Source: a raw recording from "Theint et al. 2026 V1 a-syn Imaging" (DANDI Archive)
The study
The authors inject the primary visual cortex (V1) of Thy1-jRGECO1a mice with alpha-synuclein pre-formed fibrils, which seed aggregates like those of Lewy body dementia, or with a control solution. They image the awake mice through a cranial window over the following months and ask how this pathology affects spontaneous and visually evoked neuronal activity.

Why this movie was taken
It is one of many routine recordings, not chosen for what it shows, and may be uneventful. Mouse 341, awake and head-fixed, 1 month after injection; fibrils or control is not stated. Two-photon imaging of upper-layer V1. jRGECO1a brightens in neurons and their processes when they fire; it does not report aggregates. Left: fluorescence. Right: same field, rise above each pixel's 30th percentile (dF/F, black 0%, white +75%); faint flickering grain is photon noise. By protocol, gratings in one of 8 directions drift for 1 s, with 3 s gray between; onset times and directions are not in the file. 150 frames, 0.4 s apart (four 10 Hz frames averaged, blurring fast events), a 60 s excerpt. Pixels 1.1 µm. Frames rigidly aligned; motion in depth and bleaching uncorrected. The view may be rotated or mirrored.

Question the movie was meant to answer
Which cells, if any, change in fluorescence while gratings are shown, when, and how strongly?

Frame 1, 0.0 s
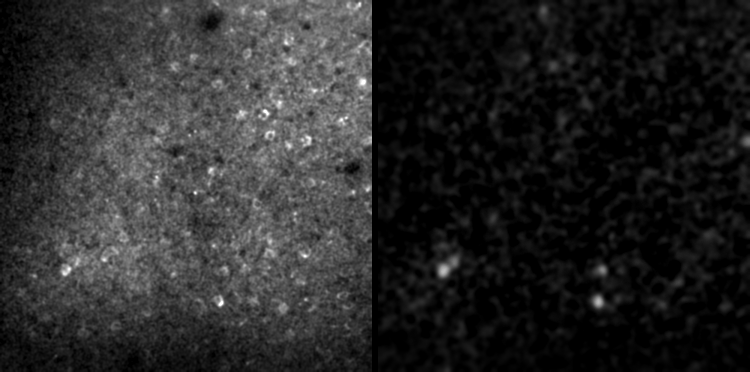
Layer 2/3-type excitatory neurons of V1, probably pyramidal cells, sit here in a dense mat of dendrites and axons. Many somata appear as rings because jRGECO1a fills the cytoplasm and is largely kept out of the nucleus, and the dark gaps are probably blood vessels. When one of these neurons fires, calcium enters through voltage-gated channels, binds the sensor and brightens it. The signal outlasts the spikes, since calcium must be cleared and the sensor must release it.

In mouse V1 generally, upper-layer neurons fire sparsely, and many prefer particular grating orientations or directions. Any one grating should therefore recruit only a subset, on top of spontaneous firing and changes with arousal or running. The experiment asks whether seeded alpha-synuclein alters that balance, though this mouse's treatment is unstated and aggregates are invisible here.

At this moment the network is mostly quiet. Only a few compact, soma-sized spots rise clearly above their own baselines: two adjacent ones at one side of the field, two more near each other farther across, and a weaker one at the edge. These neurons have probably fired recently, but without stimulus times a grating response cannot be told from spontaneous activity. Several bright ring-shaped cells show little rise, so their brightness probably reflects sensor level or resting calcium.

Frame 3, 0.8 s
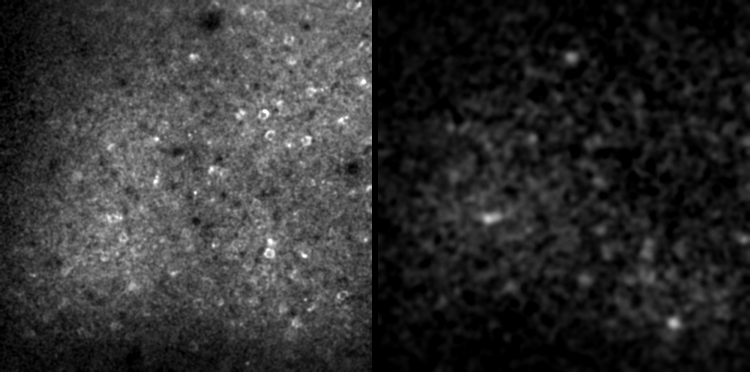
The set of active neurons turns over within a second. The cells that were bright at the start fade to faint traces by 0.4 s, leaving the network quieter than before, and by 0.8 s a different few have risen: an elongated spot, perhaps two touching somata, plus one isolated soma on either side of the field. Such quick fading fits calcium clearance after a brief burst, because jRGECO1a is fast in these transgenic mice: in V1 its signal halves in about 0.11 to 0.18 s [PMC6181368].

The neuropil between cells also brightens by 0.8 s, weakly and in patches, mostly around the elongated spot and toward the opposite lower corner. This mat pools calcium from many dendrites and axons, so its rise probably reflects shared input across the local population. A grating onset could drive that, as could a spontaneous or arousal-linked wave; one frame cannot decide. Tissue movement in depth remains an alternative, but the patchiness argues against a uniform change in brightness.

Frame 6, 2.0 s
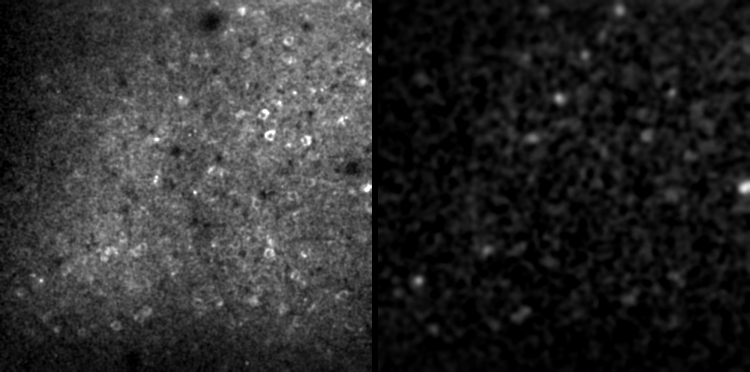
One neuron now fires much more strongly than its neighbours. Its soma rises from near baseline at 0.8 s to the brightest in the field by 1.2 s, and a short process beside it seems to brighten too, as expected if a burst of spikes lets calcium into soma and dendrite. It stays high at 1.6 s and is down to about a third of its peak by 2.0 s, so firing probably stopped and calcium was cleared.

Other neurons join briefly: a row of three somata and a few scattered cells by 1.6 s, including one bright ring-shaped cell that rises modestly. Most have faded by 2.0 s, when a few separate cells take over, with an edge cell among the strongest. The neuropil rise peaks near 1.2 s, strongest on the side of the field where it began, and then subsides, so shared input has probably waned. One brief grating could produce this sequence, but so could spontaneous activity. Resting cells nearby stay equally sharp, so these changes more likely report firing than tissue leaving the plane.

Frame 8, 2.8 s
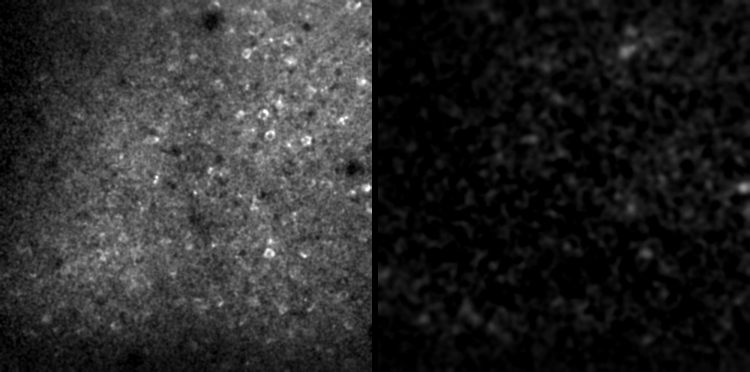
One ring-shaped neuron fires strongly but briefly, while the edge cell stays active longer. At 2.4 s the first cell's soma is among the brightest in the field, and by 2.8 s it is a ring again, with about a third of its rise left. That suggests a short burst: in Thy1-jRGECO1a mice the signal halves in under 0.2 s [PMC6181368], so most of a rise can vanish between two frames. The edge cell peaks at 2.4 s and is only dimmed at 2.8 s, probably reflecting longer or repeated firing, since the sensor alone would not hold its signal that long.

A few scattered somata, including a neighbouring pair, rise at 2.4 s and then fade. By 2.8 s the network is nearly quiet, with one modest new rise at a ring-shaped cell. The neuropil has fallen steadily since its peak and shows no new shared rise, so this looks more like sparse, independent firing than a population response, though a late response to whatever raised the neuropil remains possible.

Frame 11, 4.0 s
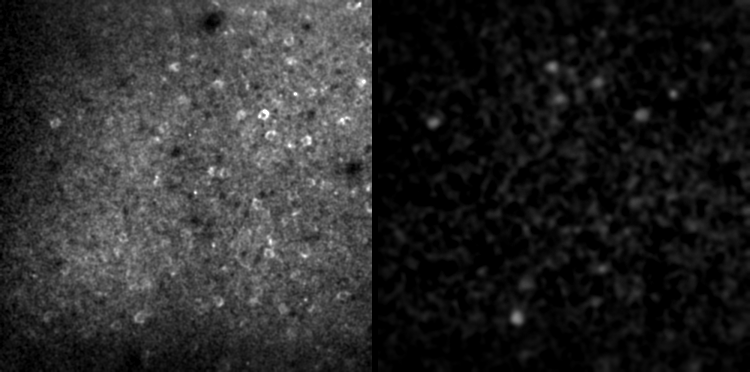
After near-quiet, several separated neurons brighten almost together by 4.0 s: a loose cluster, one soma on each of two outlying sides, and, more weakly, a ring-shaped cell already visible at rest. The two outlying somata rise most, by about 35 to 45% over their surroundings. Most of these cells were barely visible at 2.8 s, as expected for neurons with low resting calcium that show up only when they fire, and the resting rings around them stay sharp, so tissue moving in depth is not needed. The neuropil rises only faintly, giving little sign of strong shared input; this looks like scattered spontaneous firing, though a grating recruiting a sparse subset remains possible.

Before this, the edge cell stays raised at 3.2 s, with a second spot beside it, supporting prolonged or repeated firing. At 3.6 s almost every cell and the neuropil drop together by about 10%, in proportion to their brightness, and even the noise grain vanishes. Such a uniform fall is probably a brief brightness dip or small movement rather than network silence, and recovery from it may exaggerate the synchrony at 4.0 s.

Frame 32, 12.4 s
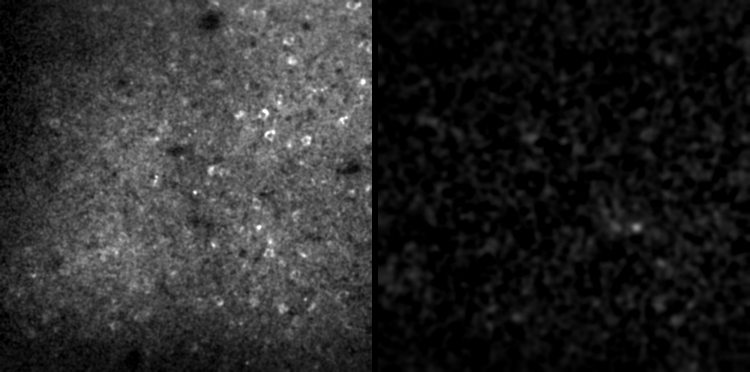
The network is almost silent again at 12.4 s, after two strong shared episodes and one long-lasting spontaneous burst. From 4.8 s a few somata brighten, and by 5.6 s the neuropil has risen by more than 20% on its responsive side, with about ten somata firing, one near the edge more than doubling its fluorescence. The episode is over by 6.0 s. A second begins at 8.8 s, rather evenly, and by 9.2 s is clearly patchy and strongest on the same side, with a different mix of cells led by one lower soma; it fades through 9.6 s. Together with the weaker rise at 1.2 s, the neuropil has now peaked three times about 4 s apart, which fits input driven by successive gratings.

As the second episode ends, two widely separated neurons, one inside the field and one at its edge, jump to the top of the +75% scale at 10.0 s and hold through 10.4 s. The inner cell was already a faint ring. Its signal stays above half its peak through 11.6 s, far longer than the sensor's own decay, so it probably kept firing, and it is gone only by 12.4 s. Because these two start after the neuropil has faded, spontaneous firing or a late response is likelier than direct drive. Now only a small spot near the inner cell remains raised, perhaps a dendrite or the edge of a soma.

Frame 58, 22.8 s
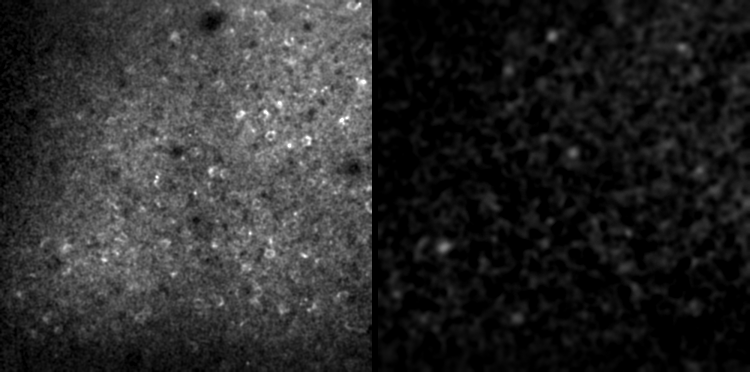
The network has passed through three more shared episodes and is nearly quiet again by 22.8 s. The neuropil rises weakly at 13.2 s, strongly at 16.8 s with several somata firing below the raised region, and again from 20.8 to 21.2 s. Counting back, its peaks fall near 1.2, 5.6, 9.2, 13.2, 16.8 and 21.2 s, about one every 4 s, so gratings probably pace them. The neurons that join differ each time, as expected if each direction drives its own subset of tuned cells.

In the last episode three separated somata rise at 20.8 s, the central one only for that frame. The lowest becomes stronger by 21.2 s, joined by a close neighbour, and both stay at the top of the scale through 21.6 s while the neuropil rise shrinks to one side and fades. Pooled synaptic input probably reached many neurons but pushed these few into bursts. They halve by 22.0 s and are nearly back at baseline by 22.4 s, a decline that calcium clearance explains without movement. Between episodes single cells also fire, such as one soma from 14.4 to 14.8 s, probably spontaneously.

At 18.4 and 19.6 s the whole field drops by about 10% in proportion to its brightness, probably a brightness or movement effect rather than silence. Now one weakly raised cell persists far from the pair.

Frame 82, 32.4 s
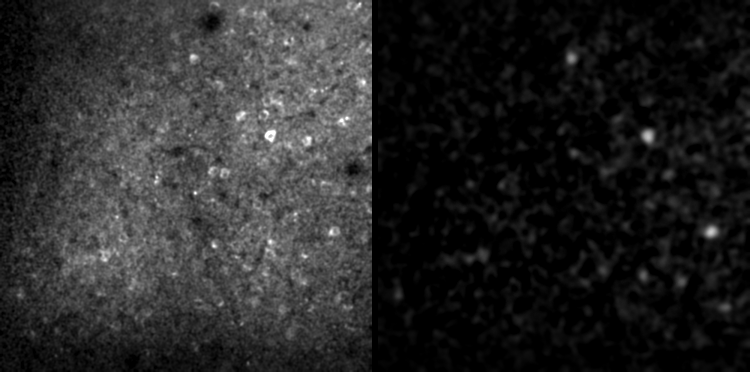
Layer 2/3 neurons keep alternating between paced, shared responses and scattered private bursts. At 24.8 s the neuropil begins another broad rise, and through 25.2 and 25.6 s it brightens by nearly 20% on its usual side while one ring-shaped cell fills to the top of the scale and holds until 26.0 s, with several weaker somata. This falls on the same 4 s rhythm as the earlier episodes, so a grating probably drove it. By contrast, at 27.2 s two other neurons fire strongly with no neuropil rise, midway between expected rises, which looks spontaneous.

The next beat is weaker: at 28.8 s two ring-shaped neurons reach the top of the scale within 0.4 s, and the neuropil rises modestly, again more on the responsive side, until 29.6 s. The upper cell is low by 29.2 s, a short burst; the lower one declines slowly and is still weakly raised at 30.0 s, probably because it kept firing. A third soma, far across the field, rises moderately at 28.8 s and again at 30.4 to 30.8 s, suggesting repeated firing. The brightening at 30.4 s is even and gone within 0.4 s, so it is more likely a brightness or movement effect.

After near silence at 32.0 s, a ring close to the earlier upper cell brightens in place at 32.4 s, and another soma strengthens from a faint rise. With little neuropil rise yet, these look like independent firing.

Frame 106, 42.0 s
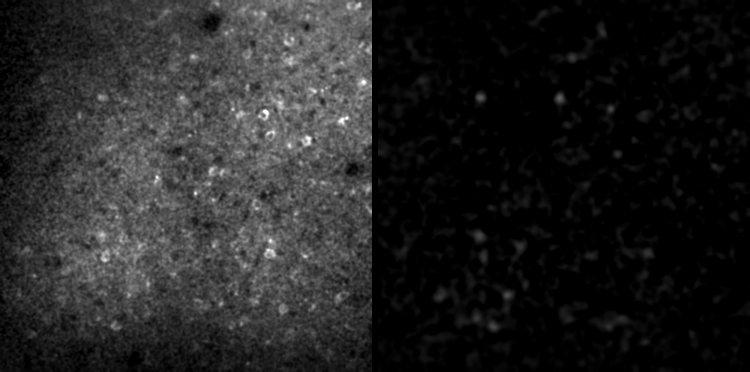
V1 has given three more shared responses, and the neurons that join repeat an earlier sequence. At 32.8 to 33.6 s a patchy neuropil rise comes with about eight strong somata, including two that also fired at 1.2 to 1.6 s. At 37.2 s a weaker rise brings back several cells active at 5.6 s, and at 41.2 s the largest rise of the three has its closest match in the episode at 9.2 s. Each recurrence comes 32 s after the first, exactly eight gratings at one every 4 s. The directions were therefore probably shown in a fixed order, and these cells respond to particular ones.

In the last episode one compact soma fires strongly at 40.4 s, just ahead of the neuropil, stays level through 41.2 s, when the neuropil peaks, and is only slightly dimmer at 41.6 s. A ring-shaped cell joins at 40.8 s, and several distant somata by 41.2 to 41.6 s, as if pooled input drove a sparse subset. By 42.0 s nearly all have faded, as fast clearance in this sensor allows. Two upper cells keep faint rises.

Between episodes other cells fire on their own: one soma far to the side is strongest at 39.2 s, with the ring that led at 32.4 s. Brief, even changes over the whole field at 34.4 to 35.6 s probably reflect brightness or movement, not firing.

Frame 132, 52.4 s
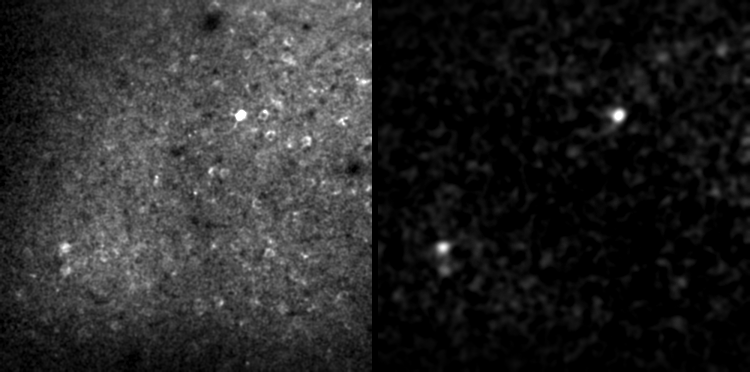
Two neurons now fire strongly while most of the network stays quiet. By 52.4 s one soma, a faint ring at 52.0 s, fills to the top of the scale, with a short extension that may be a dendrite. A distant soma rises nearly as high, with a weaker neighbour beside it; both were hard to see before, as cells with low resting calcium often are. The neuropil has not risen, so these bursts may be spontaneous, although they come just before the next expected response.

Earlier, two paced responses occurred, both modest. At 44.8 to 45.6 s the neuropil brightens slightly on its usual side with only weak somatic firing. At 48.8 to 49.6 s it brightens more, around one soma that rises from moderate to very strong and falls to a weak rise at 50.0 s, which clearance of calcium explains. The same soma fired at 17.2 s, 32 s earlier, so it is probably responding again to the same grating direction, although it also fired at 33.2 and 40.4 to 41.6 s and is not tuned to that direction alone.

Other neurons fire in the gaps with little or no neuropil rise: one upper soma at 42.4 s, one far to the side at 43.2 to 43.6 s, and a ring at 50.8 s. These bursts are as strong as the paced ones and are probably spontaneous.

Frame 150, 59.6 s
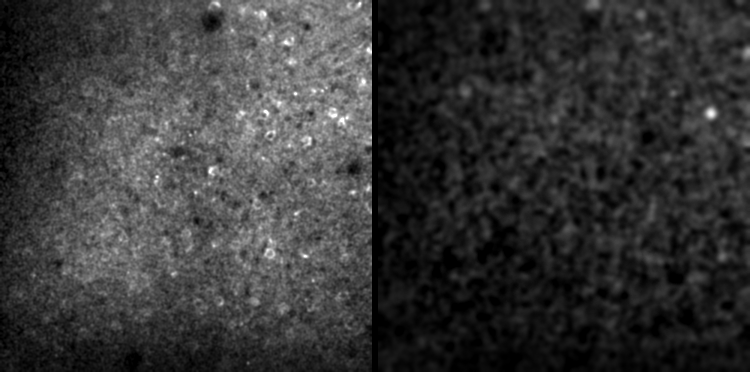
V1 gives two strong shared responses and is quiet again by the excerpt's end. From 52.8 to 53.6 s the neuropil brightens on its usual side while one lower soma and its close neighbour fire together at the top of the scale, the strongest somatic signal so far. The same pair led at 21.2 s, 32 s earlier, and also joined at 37.2 s, halfway between. With eight directions shown in a fixed order, 32 s brings the same direction back and 16 s probably brings the opposite direction of the same orientation, so these cells look orientation-tuned.

A different neuron then fires between gratings, from 54.0 to 54.8 s and again from 56.0 to 56.4 s, with no matching neuropil rise, so it is probably spontaneously active. At 56.8 s the neuropil begins its last and one of its largest rises, about 20% by 57.2 s on the responsive side. Cells peak in turn: one at 56.8 s, a ring at 57.2 s that had also led at 25.2 s, 32 s before, and another soma and a cluster within the raised neuropil at 57.6 s. One lower cell stays high through 57.6 s and fades by 58.4 s, probably as its firing tapers. The neuropil falls back by 58.0 s, as fast calcium clearance permits.

At 58.8 and 59.6 s the background brightens evenly, probably a brightness or movement effect; at 59.6 s one ring-shaped neuron rises alone.

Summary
Layer 2/3-type excitatory neurons in this V1 field fire sparsely, within a neuropil that pools calcium from many axons and dendrites. When a cell bursts, calcium enters and jRGECO1a brightens; in these transgenic mice the signal halves in under 0.2 s once firing stops [PMC6181368], so signals lasting a second probably mean continued firing.

The neuropil brightens once in every 4 s cycle of the excerpt, always about 0.8 to 1.6 s into the cycle, all 15 times. The largest rises, about 20%, come near 5.6, 9.2, 16.8, 25.2, 41.2 and 57.2 s; those near 1.2, 28.8 and 45.2 s are weak. The rises are much stronger on one side of the field, as local input would be and a screen or laser artefact would not. Two of three other grating recordings share the 4 s rhythm, whereas two black-screen recordings, one from this mouse, lack it. Gratings therefore almost certainly drive these episodes, in line with reliable neuropil responses to gratings in mouse V1 [PMC5519560]. Spontaneous bursts fill the gaps. Brief whole-field dips and even rises probably reflect brightness changes or movement. The effect of alpha-synuclein cannot be judged here.

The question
Largely yes, although onset times must be inferred from the rhythm. About a third of the detected active sources (40 of 122) brighten preferentially in the response window; a mock window elsewhere in the cycle gave 10. Neuropil rises are about 8 to 24% on the responsive side. The strongest somata exceed the +75% ceiling; one lower cell reaches at least +150% at 53.2 s, with another response at 21.2 s. The upper kymograph source responds near 1.6, 5.6, 21.2, 33.2, 37.2, 53.2 and 57.2 s, always at the same point in the cycle. The lower one is only loosely tied to the cycle and often fires outside it (2.4, 8.0, 11.2, 35.6 s). Actual directions, and so preferred angles, remain unknown.

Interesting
1. The pattern of responding cells repeats after 32 s, which is eight gratings. Response patterns 32 s apart correlate at about 0.39 on average and those 16 s apart at 0.26, against about 0.1 at most other spacings; shuffling the order of the responses never matched either value. The directions were probably shown in a fixed order, with opposite directions four gratings apart, so direction and orientation tuning are visible in this one minute. High confidence for the repeat, moderate for the order; test with the stimulus log.

2. The two neighbouring kymograph sources, about 11 µm apart, are uncorrelated (r about 0.02): the upper is tuned and paced, the lower mostly fires independently. They are probably distinct cells with different inputs, close together as mixed tuning in mouse V1 allows. Moderate confidence; test with a depth stack and tuning curves.

3. Some of the strongest bursts avoid the response window: one cell at 10.0 to 11.6, 27.2 and 38.8 s, another at 42.4 and 54.0 to 56.4 s, and a third at 39.2 and 43.6 s. They may be spontaneous, or cells suppressed by gratings or firing when the gray returns. Low to moderate confidence; test with repeated trials and gray-screen recordings of the same cells.

